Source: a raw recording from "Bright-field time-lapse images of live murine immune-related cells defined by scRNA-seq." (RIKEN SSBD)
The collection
Single live mouse cells were filmed without labels, then isolated by an automated cell picker and profiled by single-cell RNA sequencing, which gave each cell its type. One set covers three cell lines (T cell, leukemia, hematopoietic progenitor); the other covers primary peripheral blood mononuclear cells (CD4+ T, CD8+ T and B cells). The collection pairs each cell's movie with its type.

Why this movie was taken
It is one recording of many, not chosen for any event. The target is a primary blood B cell; any other cell in view is of unknown type. Greyscale bright field, one focal plane, Nikon Ti2-E inverted microscope, 20x objective. Brightness is optical contrast and depends on focus; there is no reporter. 30 frames, 1 min apart, 0 to 29 min. The field is 32 x 32 µm, enlarged 4x to 400 x 400 px (0.08 µm per pixel), with one fixed contrast and no frames dropped or averaged. The crop appears re-centred on the cell in each frame (inferred), so travel cannot be read from position, and other objects may shift because the crop moves. No treatment or control is recorded; medium, temperature and substrate are unknown.

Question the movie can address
Do the cell's outline, size, internal texture and surroundings change over 29 min, and if so, when and how?

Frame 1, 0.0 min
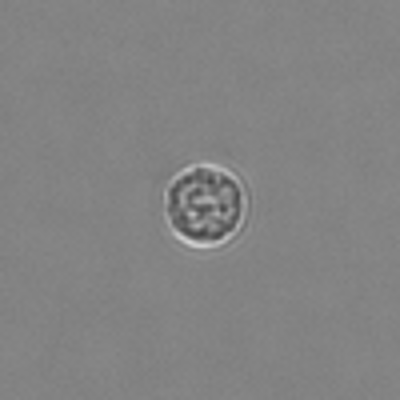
The target is a primary mouse blood B cell, an identity assigned by later RNA sequencing rather than by its appearance. A circulating B cell is typically small and quiescent: a large, heterochromatin-rich nucleus nearly fills it, leaving a thin cytoplasmic rim with mitochondria and other organelles. Beneath the membrane, cortical actin, linked to the membrane by ERM proteins, maintains tension and supports microvilli too fine to resolve here. In other work, chemokines, integrin ligands or antigen receptor engagement loosen this cortex, so that the cell polarizes, crawls or spreads. No stimulus is recorded here, so the movie asks whether an apparently undisturbed cell holds its shape and internal order or changes within half an hour.

At the start the B cell is rounded and unpolarized, about 6.5 µm across, as expected for a resting lymphocyte. Its smooth, closed outline, without a lamellipodium, uropod or bleb, suggests an even cortical tension and little spreading on the substrate. The mottled interior probably combines clumped chromatin with overlying organelles, though bright field cannot separate them and focus shapes the pattern. The intact edge and structured interior fit a living cell but do not prove viability. No neighbour touches it, so contact with another cell is not shaping it now.

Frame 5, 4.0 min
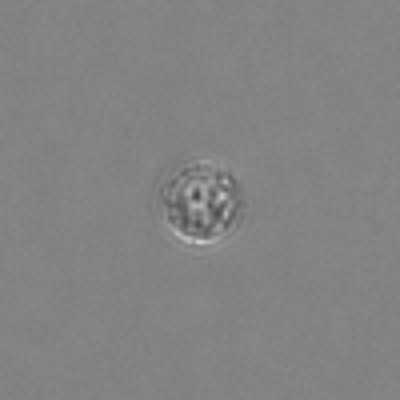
The B cell stays rounded and about the same width over these four minutes, sending out no clear protrusion and forming no uropod, so its cortex is probably still resisting deformation and nothing indicates that it has begun to polarize or spread.

Its interior does not hold one arrangement: the mottling differs at each minute, and by 4 min a small dense spot ringed by a paler zone lies near the centre, with refractile granules along one flank. Mitochondria and vesicles moving in the thin cytoplasm could contribute, but heterochromatin clumps would not normally reorganize this fast. More likely, a loosely attached cell is rolling or rocking, presenting new faces.

The bright rim strengthens at 1 min, then fades unevenly, surviving mainly along one side. Focus drift or tilt could explain this and some of the internal change, so the slightly irregular edge at 4 min is not yet evidence of ruffling, blebbing or membrane damage.

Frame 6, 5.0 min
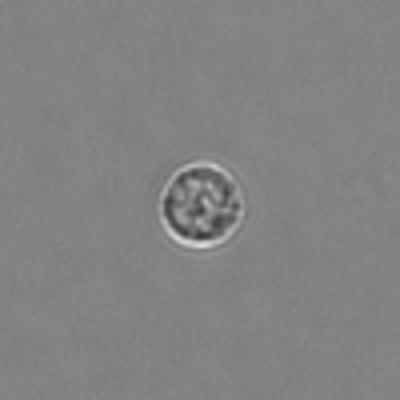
The B cell is still round and unpolarized at 5 min, with no sign that it has begun to spread, crawl or bleb. A smooth, continuous rim again encloses the whole cell, where a minute earlier it was distinct mainly along one side. The irregular edge at 4 min therefore left no lasting deformation and was probably optical, with the cortex evenly tensed throughout. The rim lies at the same radius as a minute earlier, about 3.2 µm, so the cell has not swollen; it only looks fuller because the rim is brighter.

The fine granules and the ringed central spot have given way to broader dense and pale patches. The coarse pattern would suit clumped heterochromatin in a nucleus that nearly fills the cell, but organelles above or below it could contribute. A change in the cell's height relative to the focal plane is the simplest explanation for the rim, and it would also alter the interior pattern. Rolling remains an equally open cause of the interior change.

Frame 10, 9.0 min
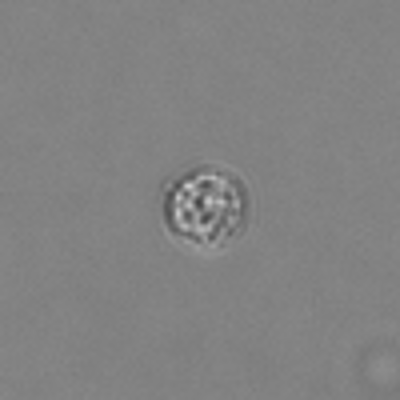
The B cell keeps its rounded, unpolarized form through 9 min, at about the same width, so its cortex is probably still holding tension without being remodelled for crawling or spreading. The edge turns uneven along one flank at 6 min but is smooth again by 7 min, too brief and indistinct to call a bleb or ruffle.

The interior changes more than the outline. Between 7 and 8 min the rim looks much alike, yet coarse patches give way to narrow streaks. Focus alone is therefore a poor explanation, and slow rotation of a weakly attached cell, or organelles shifting around the nucleus, is more likely. One-minute sampling cannot separate these.

By 9 min bright granules sit inside a dark margin. This reversal of edge contrast points to a focal shift, so the granules are not evidence of new vesicles or chromatin condensation. A blurred object, perhaps another cell, has entered the field but lies well clear of the B cell.

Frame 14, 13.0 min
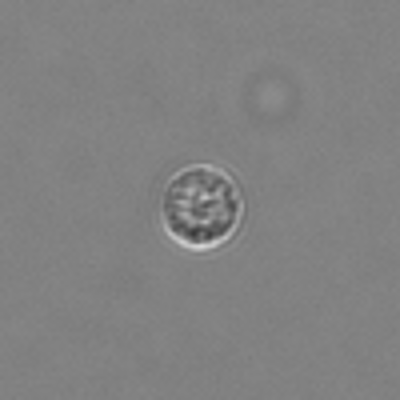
The B cell remains a round, unspread lymphocyte about 6.5 µm across, with no leading edge or uropod. By 13 min a bright, smooth rim again encloses it, so the dark, granular margin at 9 min left no lasting change.

The interior still looks different every minute: granules become curved streaks, then coarse patches, then parallel streaks at 12 min. With the outline so stable, rotation of a weakly held cell, together with small height changes, remains the likelier cause than chromatin or organelles being rebuilt. The rim stays brightest along the same flank that was brightest in the first minutes, however the interior turns beneath it. A side that stays fixed while the interior changes points to tilt or uneven optics, and is not evidence of polarity.

The blurred object moves relative to the B cell by roughly 5–10 µm per minute until 12 min, then by only about 2 µm, without touching it. Either could be moving. If the B cell is, its round shape favours passive drift over crawling, which in other lymphocytes usually involves polarization.

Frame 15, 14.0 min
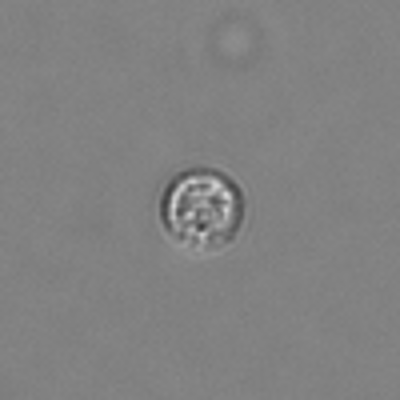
The B cell is still round and unspread at 14 min, about 6.5 µm across, so its cortex probably keeps the tension of a resting lymphocyte. The bright rim of 13 min has become a dark margin around a bright inner ring, much like the reversal at 9 min. A height or focus change explains this best; the inner ring need not be the nuclear envelope, nor the bright grains new vesicles.

The dark margin fades along one side, next to a small dense spot, on the same flank where the rim has been brightest since the first minutes. Because that side has stayed put while the interior rearranged, a tilted cell or uneven optics fits better than organelles gathered in a thicker pocket of cytoplasm beside the nucleus. The faint outer edge still closes around that flank, so a bleb or ruptured membrane is not supported.

The blurred object shifts about 5 µm relative to the B cell and ends farther away, so its slowing was temporary and no contact is forming.

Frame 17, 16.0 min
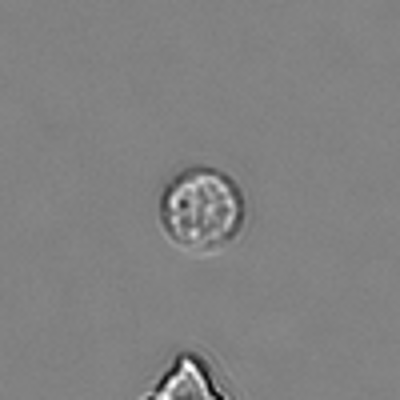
The B cell is still a round, closed lymphocyte about 6.5 µm across, so its cortex probably remains tensed without polarizing or spreading. Its dark margin and inner bright ring persist from 14 to 16 min while the interior rearranges, which favours rolling of a loosely held cell, or organelle movement, over focus alone. The dense spot is indistinct at 15 min; a similar one lies about 2.5 µm away at 16 min, but it may not be the same structure.

The pale flank stays on one side while the interior changes, again favouring an optical cause over a pocket of organelles carried by the cell.

The blurred object is gone by 15 min, and at 16 min a sharp, angular body appears on the opposite side, about 8 µm from the B cell. Passive drift of the B cell could explain both. The newcomer may be an adherent cell or debris; it is not touching the B cell, which shows no shape response.

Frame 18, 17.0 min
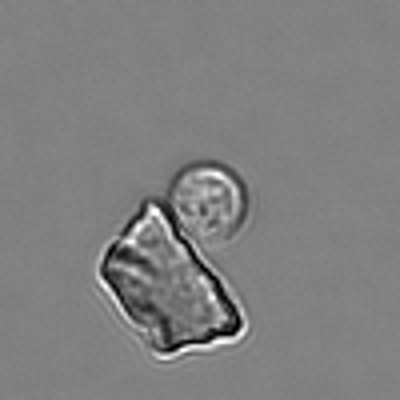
The B cell has come alongside the angular body, closing a gap of about 8 µm within a minute, yet it stays round and about 6.5 µm across. A relative shift of roughly 12 µm in a minute, with no leading edge or uropod, favours passive drift of either one over crawling. Their edges abut or overlap, but one focal plane cannot prove membrane contact. The B cell's margin is obscured there, so slight flattening could be missed; no obvious protrusion or spreading marks a response, although one minute may be too short for one.

Now mostly in view, the body is about 12 µm long, with straight sides, sharp corners and crease-like bands. This makes a flake of debris likelier than the adherent cell considered earlier, though a flattened cell is not excluded.

The B cell's interior rearranges again, and a dense spot now lies nearer its centre. If it is the same structure as at 16 min, rolling could have carried it there.

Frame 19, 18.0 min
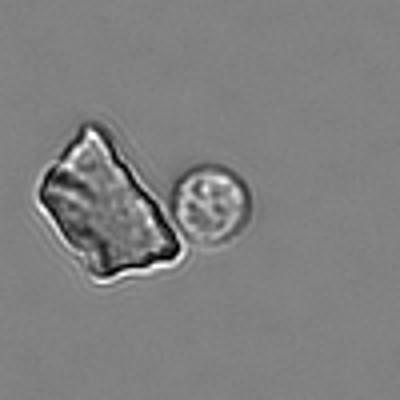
The B cell probably drifts along the angular body without being captured by it. It moves about 8 µm relative to the body in a minute, nearly parallel to the body's long side, from one corner toward the other. It remains round, about 6.5 µm across, with no leading edge, uropod or tether, so any contact is not visibly holding it. The side facing the body is clearer now and still curved, arguing against lasting flattening or spreading there.

The body keeps its orientation, outline and creases, as a rigid flake fixed to the substrate would, making the B cell the likelier mover. It also serves as a focus reference: it looks unchanged while the B cell's interior becomes several dense patches separated by pale bands. Drift of the whole focal plane therefore explains this change poorly; rolling, or a change in the cell's own height, fits better. The patches suit clumped heterochromatin, but overlying organelles remain possible.

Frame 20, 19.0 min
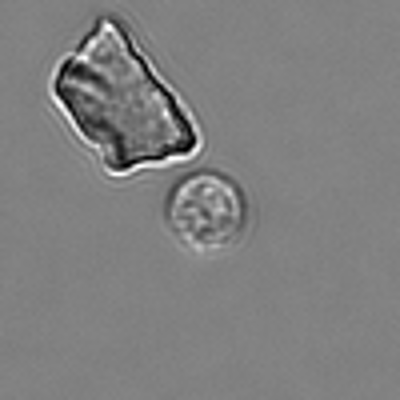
The B cell leaves the angular body without being caught by it. It has shifted about 9 µm relative to the body in a minute, rounded the corner it was approaching, and now lies beyond the short end with a gap of roughly 1.5 µm. No membrane tether or trailing uropod spans that gap, and the formerly adjacent side is smoothly curved. Any contact was therefore brief and left no visible adhesion or deformation, supporting passive drift in fluid. A straight path would have overlapped the corner, so the cell probably slid around it or passed at a different height.

The B cell is still about 6.5 µm across and unpolarized, while its broad dense patches have become a finer mottling. The body again looks unchanged, so rolling or a change in cell height remains likelier than whole-plane focus drift. The side away from the body has a fainter margin with a few bright grains, but such weak edges have come and gone before, so this does not show blebbing or vesicle release.

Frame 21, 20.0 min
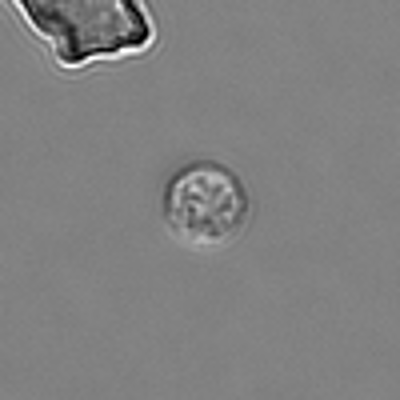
The B cell is carried clear of the angular body without any sign of having stuck to it. It shifts about 9 µm relative to the body in a minute, widening the gap from roughly 1.5 to 10 µm, with no tether or trailing uropod between them.

Since 16 min it has moved 8–12 µm per minute relative to the body on a nearly straight course, and the blurred object passed it along much the same line between 9 and 14 min. Two separate objects passing the same way make the B cell the likelier traveller, and a heading held this long suits slow fluid flow better than crawling, which in lymph nodes typically wanders. Transferred B cells crawl at a similar 7.9 ± 4.7 µm per minute in mouse lymph nodes [PMC9627044], so speed alone cannot exclude migration; the straight path and the unpolarized shape are the stronger evidence for drift.

The B cell remains round and about 6.5 µm across, so the encounter has left no visible spreading or lasting deformation. Its mottling has rearranged again, while its weak, bright-edged flank stays on the same side. A rolling cell should carry a real surface feature around with it, so that flank is more likely optical than blebbing or a vesicle cluster.

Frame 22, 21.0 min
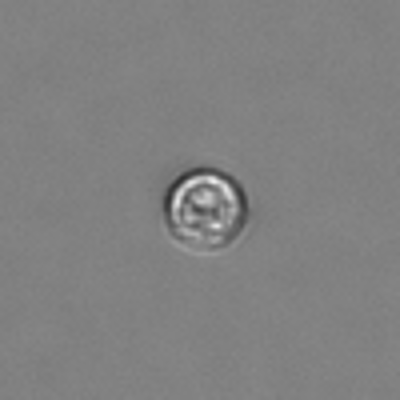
The B cell has probably kept drifting as a round, unattached lymphocyte. The angular body has left view, which needs a relative shift of at least about 5 µm in this minute. That fits the earlier pace of about 9 µm per minute but cannot confirm it. The cell is still about 6.5 µm across, with no leading edge, uropod or trailing tether, so the encounter has left no visible delayed spreading or polarization two minutes after separation.

Its scattered mottling has given way to a pale central area crossed by a dense bar, inside a stronger bright ring and darker margin. The ring resembles that at 14 min, so a return to a similar height or focus is likelier than a new structure such as a condensed nucleus; rolling may add to the internal change. With the body gone, whole-plane focus drift can no longer be checked. The weak flank stays on the same side, and a thin outer edge still closes around it, again favouring an optical cause over blebbing or rupture.

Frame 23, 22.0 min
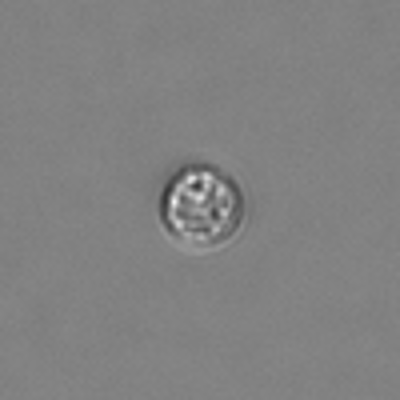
The B cell remains a round, unpolarized lymphocyte about 6.5 µm across, so its cortex is probably still holding tension, with no late response to the angular body now three minutes after they separated. Nothing else is in view, so whether it is still drifting cannot be judged.

The interior changes most. The central bar and smooth inner ring break up into bright grains around two compact dense spots about 2.5 µm apart. The dark margin largely persists, so a large change in height or focus is less likely; rolling, or organelles moving over the nucleus, fits better. The ring's loss also argues against its being the nuclear envelope. The spots could be chromatin clumps or organelles seen from a new side, and such a fast change is not evidence of chromatin condensation.

The margin gains a shallow notch, under 0.5 µm deep, on one side. Nothing bulges beyond the outline, so this is not a bleb, and one frame cannot establish a real dent. The weak flank stays in place while the grains there change, again suggesting optics.

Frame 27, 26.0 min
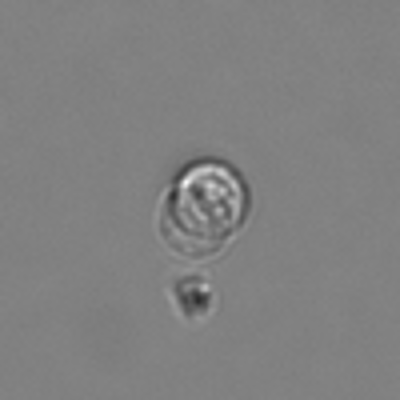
The B cell has gained a pale, thin-rimmed companion about 6 µm across, absent at 23 min but overlapping one flank by 24 min. To come from outside the view it would have had to shift about 14 µm in a minute, more than any object so far, so it may instead have come into focus from another height. Its size suits an erythrocyte, an erythrocyte ghost or another small lymphocyte. The near-empty interior at 24 min favours a ghost, but faint grain appears in it by 25–26 min, so this is only a guess. A balloon-like bleb of the B cell is the main alternative. A separate body looks likelier: the B cell keeps its 6.5 µm width, and by 26 min its margin can be followed through the overlap while the companion's rim continues beside it. A retracting bleb should shrink, whereas here two similar-sized outlines slide together.

Their centres close slowly, from about 4.7 to 3 to 2 µm. Meanwhile a dark, angular fragment enters, shifting at least 8 µm relative to the pair in the last minute. The B cell and companion may therefore be drifting together, perhaps loosely stuck, past stationary debris. The B cell shows no spreading or polarization, and the dark spot where the rims cross is probably optical overlap.

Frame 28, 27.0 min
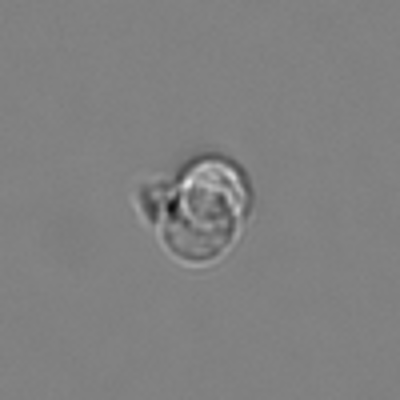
The B cell and its companion probably lie partly stacked at different heights, as two separate bodies and not one cell with a bleb. Both curved margins can now be followed through much of the overlap, and their edge contrast is opposite: the B cell keeps a dark outer margin, while the companion gains a bright outer rim with a dark inner edge.

Their centres move from about 2 to 3 µm apart, so the earlier approach was not steady engulfment or tightening adhesion. The companion's rim is sharper and its interior less empty, which weakens the erythrocyte-ghost guess; a pale intact cell partly out of focus is also possible.

The dark fragment shifts about 8 µm relative to the pair and now abuts or overlaps both near their junction, which fits the pair still drifting together past stationary debris. The very dark spot there is probably the fragment's own core, not a B-cell structure. The B cell's visible margin stays round, without a leading edge or uropod, though the overlap could hide local flattening.

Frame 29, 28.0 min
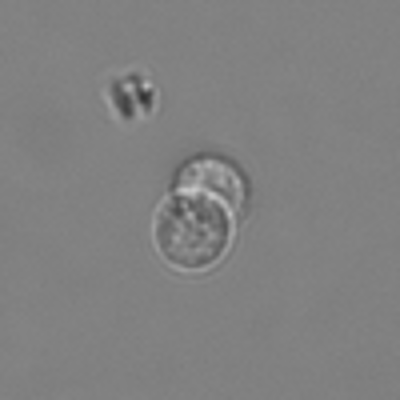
The B cell and its companion are probably two intact, rounded cells drifting together, partly stacked and perhaps loosely stuck. The companion now has a complete smooth rim, about 6.5 µm across, enclosing granular mottling like the B cell's earlier in the movie but only about half as contrasted. That makes the erythrocyte-ghost guess unlikely and a small lymphocyte plausible, though its type is unknown. The dark-margined cell has itself paled inside, below anything seen in the B cell before. Calling it the B cell therefore rests on position and edge contrast followed through the overlap, not on its texture, and is less secure.

Their centres stay about 3 µm apart, while the dark fragment shifts roughly 9 µm relative to both and comes clear. It keeps its orientation, as debris fixed to the substrate would, and passes in the same direction as the angular body did, so the drift has probably held one heading since the earlier encounter. The fragment carries its dark cores away and leaves no visible tether or lasting dent.

The companion's rim stays convex through the overlap, without the broad flattened interface typical of a mature immune synapse. The B cell's margin there is no longer traceable, so local deformation could be hidden, but its exposed side shows no spreading or polarization.

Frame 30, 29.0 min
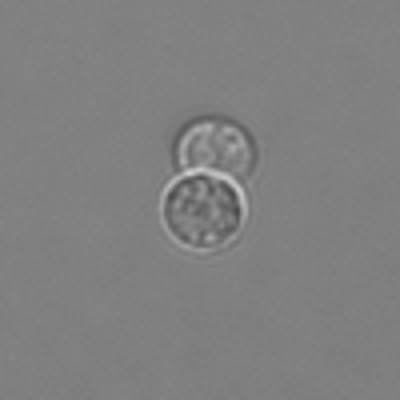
The B cell and its companion are probably sliding or rolling off each other, not tightening a contact. Their centres widen from about 3 to 4.4 µm, close to the spacing when they met, so their overlap has come and gone within five minutes. The companion separates on the side from which it came, so the two did not cross. Their opposite edge contrasts persist, as expected of two cells at different heights, and if they touch, one may be settling beside the other.

The dark fragment has left view, needing at least about 8 µm of relative shift, in line with its earlier pace and with the pair still drifting together. Weak adhesion or a shared current could keep them close.

Both interiors rearrange while the outlines stay round at about 6.5–7 µm, again favouring rolling. The B cell's interior has paled further, to about half its usual contrast, which a height change could cause. The companion's rim shows a slight corner where it crosses the B cell, perhaps optical and too small to indicate a synapse. The movie ends with no clear sign that the B cell spread, polarized or blebbed. The view, centred on the pair's midpoint for the previous three minutes, is now centred on the companion, so which of the two was later sequenced remains uncertain.

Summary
A resting B cell is mostly nucleus, held round by tensed cortical actin; crawling or spreading would require that cortex to be remodelled. None of this was clearly seen in 29 minutes. Edge irregularities at 4 and 6 min were transient. The mottled interior changed almost every minute, more likely through rolling and small height changes than chromatin rebuilding, though organelle movement may contribute.

Three separate objects passed the B cell in much the same direction: a blurred one (9–14 min), an angular body, probably fixed debris (16–20), and a fragment (26–28). The shared heading, at about 2–12 µm per minute, suggests that the B cell itself travelled steadily one way. Its straight path and round shape favour passive drift over crawling. It abutted or overlapped the angular body at 17–18 min, then separated without a tether or lasting deformation.

By 24 min a second rounded body overlapped it. First taken for a possible erythrocyte ghost or bleb, it had by 28 min a complete rim and mottled interior, so it is probably another small cell. The pair seemed to drift together past debris, their centres closing to about 2 µm, then widening to about 4.3 µm by 29 min.

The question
Partly answered. The B cell's outline and size show no clear lasting change: it is round and about 6.5 µm across at 0, 13, 18 and 22 min. The shallow notch at 22 min is about one camera pixel deep and may be optical. One optical change does last: the rim is bright until 8 min, alternates until 13 min and is dark from 14 min on, so the cell's height or the focus shifted. The brighter or weaker flank stays on one side almost throughout, as uneven optics would produce. The interior changes throughout, even from 17 to 19 min while the angular body looks unchanged, arguing against whole-plane focus drift. One focal plane each minute cannot separate rolling, height change and organelle movement. Surroundings clearly change, through the three passing objects and a second cell (24–29). After 24 min identity is less certain. The dark-margined cell keeps its place behind the companion, so it is probably still the B cell, but its interior pales to about half its usual contrast by 29 min, and the crop then centres on the companion. The tracking, or my labels, may have swapped them.

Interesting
1. The interior rearranges each minute inside a stable outline. Rolling of a weakly held cell is my preferred explanation (moderate confidence). Another B cell of the collection, with nearly constant edge contrast, rearranges as fast, so focus drift is not needed. Fast z-stacks with DNA and mitochondrial dyes would show whether nucleus and organelles turn together; the changes should slow in cells gently embedded in soft agarose if rolling causes them.

2. The B cell passes debris without visible capture or spreading, on a nearly straight course. B cells crawl at similar speeds in mouse lymph nodes, 7.9 ± 4.7 µm per minute [PMC9627044], so the direction and shape, not the speed, argue for drift. Lack of capture could mean low integrin activity, or simply no ligand and no true contact (low confidence about adhesion, moderate about drift). Inert beads would measure flow; ICAM-1-coated surfaces with or without CXCL13, and an integrin-blocking antibody, would test adhesive capacity.

3. Two round cells overlap and seem to travel together without an obvious flattened interface. Weak adhesion or a shared current could explain this (low confidence on adhesion). It also matters for matching the movie to a transcriptome. Two membrane dyes with z-stacks would reveal contact and identity; gentle flow would test adhesion, and picking cells with distinct genotypes would reveal doublets or swaps.

